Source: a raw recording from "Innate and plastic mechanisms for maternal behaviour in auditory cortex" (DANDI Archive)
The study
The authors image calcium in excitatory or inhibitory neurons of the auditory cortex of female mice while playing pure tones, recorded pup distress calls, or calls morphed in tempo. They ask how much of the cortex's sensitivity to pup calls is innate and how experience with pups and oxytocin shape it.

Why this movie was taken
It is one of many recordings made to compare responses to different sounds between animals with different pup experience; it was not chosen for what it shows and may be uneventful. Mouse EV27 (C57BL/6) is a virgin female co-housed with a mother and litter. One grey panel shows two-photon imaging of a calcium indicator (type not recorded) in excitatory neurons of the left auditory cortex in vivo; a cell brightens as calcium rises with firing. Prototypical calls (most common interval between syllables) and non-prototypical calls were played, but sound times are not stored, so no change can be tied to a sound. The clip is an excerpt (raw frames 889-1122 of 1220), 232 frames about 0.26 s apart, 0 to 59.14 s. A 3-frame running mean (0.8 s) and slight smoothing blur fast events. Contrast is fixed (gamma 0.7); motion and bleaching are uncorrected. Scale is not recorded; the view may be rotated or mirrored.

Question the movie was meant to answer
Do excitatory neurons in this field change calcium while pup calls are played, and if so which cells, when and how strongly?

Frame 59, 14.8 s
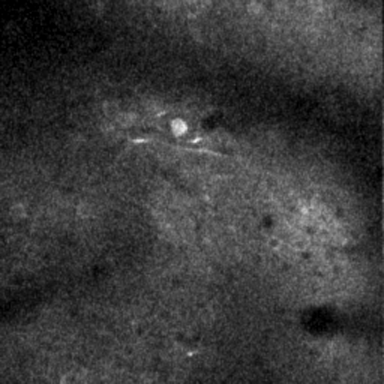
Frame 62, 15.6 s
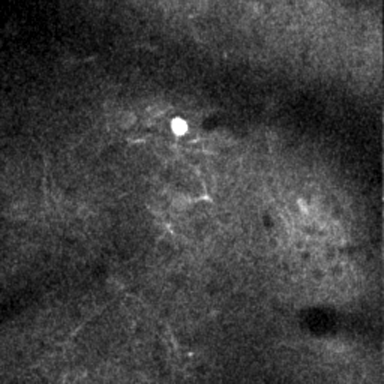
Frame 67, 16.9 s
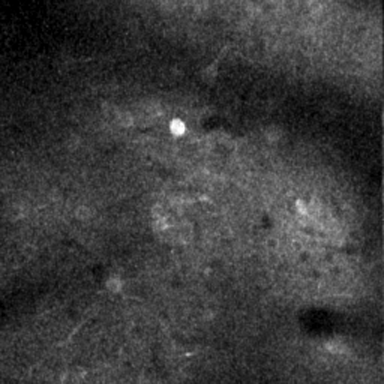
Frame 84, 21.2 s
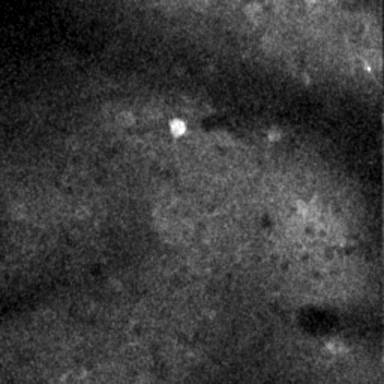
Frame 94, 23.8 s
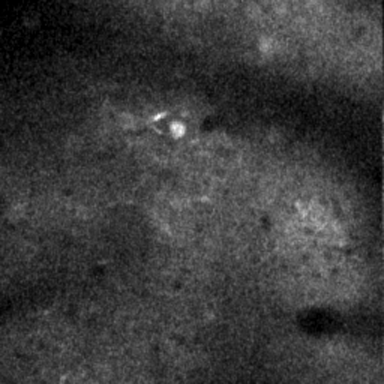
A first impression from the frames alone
Several unrelated structures recur at intervals near 8.5 s or twice that, which hints at a hidden clock. Seen: the diverging-process neuron lights near 8, 16.1, 33.5, 43 (weak) and 51.7 s. These gaps are about 8 to 9.5 s, plus one of about 17 s, as if one cycle near 25 s was skipped. Other structures repeat with a similar long gap. The short curved process peaks at 18.2 and 35.6 s. A soma in the vessel shadow is visible at 10.0, 18.4 and 35.1 s. The same two distant fine processes are lit together at 10.0 and again at 26.9 s. Inference: periodic sound delivery with a response probability below one could impose such timing, and so could a slow cortical rhythm. The notes treated only one neuron as recurrent and saw no field rhythm. The intervals were picked out after the fact from many events, so chance is a real rival. Other cells, such as the central neuron at 30, 43 and 54.8 s, do not fit.

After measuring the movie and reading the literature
Repeated flashes are real; no proven shared clock
Several cells in this patch of mouse hearing cortex flash repeatedly and one does so fairly evenly, about every 8.8 seconds with some beats missed, but only 1 of 14 repeatedly active spots keeps such a beat (as chance predicts) and none of five other recordings shows it, so a hidden common clock is not established.

First, what could not be tested: sound times are not stored, the source Methods were unreadable, and only 59 s of the recording was available. So the cause of any timing is untested.

A virgin female mouse that had lived with a mother and litter heard pup calls while excitatory neurons in her auditory cortex were imaged. The first reader saw several structures light at intervals of about 8.5 s, or twice that, and suspected a hidden clock.

The flashes are real. The neuron with two diverging processes lights at 7.9, 16.1, 33.5 and 51.7 s, and in one process at 43.0 s; its soma brightens with them, clearly at two of the events and weakly at the rest. The curved process peaks at 18.2 and 35.6 s, the vessel-shadow soma at 9.7, 18.7 and 34.8 s, and the fine processes near 10 and 27 s. But the lists were selective: the fine processes also flash at 41.7, 46.8 and 54.8 s, and the vessel-shadow soma at 28.2 s.

Is there a shared clock? Only 1 of 14 regions with three or more events keeps the beat, as chance predicts. The diverging neuron is the most regular, but after correcting for that choice p=0.32. None of five other movies, two from the same mouse, has the interval excess. The method is not blind: a synthetic 8.5 s beat driving 30% of regions was recovered in 93% of runs.

Some measurements lean the other way. Intervals near 8.5 and 17 s are over-represented in this movie (12 against 6.1), and not because of the diverging neuron. Part of this is one cell counted four times; after merging, the excess survives a scan of periods at the lowest event threshold (p=0.045) but not at the two higher ones (0.35, 0.38). The field has a component at 8.05 s, rather than 8.5 s. Its neighbourhood alone gives p about 0.01, but that window was chosen after seeing the peak; across all periods p is 0.11-0.16.

The best reading, at about 72%, is sparse, irregular activity with intervals picked afterwards. The nearest known result is that repeated sounds recruit differing sparse ensembles in auditory cortex; nothing established here goes beyond it. A fixed sound schedule with call-selective cells remains possible (about 20%) and would be ordinary. Frame averaging (0.8 s) cannot create such intervals, but an excerpt of seven cycles can make chance look periodic. The full recording with its sound log would settle it.

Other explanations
(1) Sounds at a fixed interval with sparse, call-selective responses (about 20%). For: pup calls were played; the weak 8.05 s component and interval excess; cells preferring different interleaved calls would differ in phase. Against: no shared phase, 0 of 5 repeats, no trial length shared across movies, though stimulus sets differ between movies. Cannot be decided without sound times.
(2) Slow internal rhythm or arousal cycle near 0.12 Hz (about 5%). For: field bursts (Fano 1.75); autocorrelation bumps near 8, 16 and 24 s just touch the pointwise envelope. Against: mean-intensity peaks at about 7, 15.6, 19.8, 24, 33.3, 35, 41, 52 and 56 s are irregular; scan p=0.11-0.16.
(3) A pacemaker in the diverging neuron alone (about 2%). For: R=0.976. Against: corrected p=0.32.
(4) Motion, focus, display or averaging artefact (about 1%). Against: each event has one structure's shape, fast rise and slow decay; drift is slow; contrast is fixed; no duplicate frames. The 3-frame mean links only neighbouring frames (0.8 s) and cannot make 8 s intervals. The excerpt matters more: 59 s of about 312 s holds only seven 8.5 s cycles, so chance spacing can look periodic.

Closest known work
Nearest: PMC12685297 (opened, passages): repeated sounds activate differing sparse ensembles in auditory cortex with high trial-by-trial variability. Same: sparse, unreliable activity. Differs: sound times known, no ~8 s interval. Nothing established is left as new here. PMC3527822 (opened, passages): spontaneous population activity with up/down states in rat auditory cortex; electrophysiology, faster. PMC7244196 (opened, passages): periodic infra-slow calcium rhythms in accessory olfactory bulb output neurons; another region, shown across ensembles. PMC6974354 (opened, passages): transients highly correlated across compartments of one cortical neuron; supports counting the diverging processes, and probably the fine processes, as one cell each. PMC8387235 (opened): same field, co-housed virgins; passages read give a 1 s call-response window, no inter-trial interval. PMC10070758 (abstract only): infra-slow prefrontal and hippocampal rhythms in awake rats, about 0.4 Hz.

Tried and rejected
Folding onsets at 10-40 raw frames: several movies were individually significant with independently shifted ROIs (for example tones at 20, 25, 34 and 40; 15980560 at 15, 25, 30, 34 and 40), and 3 of 6 peaked at frame 2 of a 20-frame fold; retested with bursts preserved and all lengths 8-48, no common grid (p=0.25; 20 frames p=0.29). Independently shifted ROIs as the only null: rejected, as it gives scan p≤0.01 in 5 of 6 movies, including the main one, at different periods. Split halves of the main movie agree in phase within 0.06 cycle at 8.05 s and 0.11-0.17 at 8.5-8.7 s, which favours 8.05 s, but their own best periods are 8.2 and 7.5 s: too short to decide. Merging rules for duplicate ROIs: both reported, since the result depends on rule and threshold; the stricter rule also merges the curved process with another co-active process. Source Methods: not available.

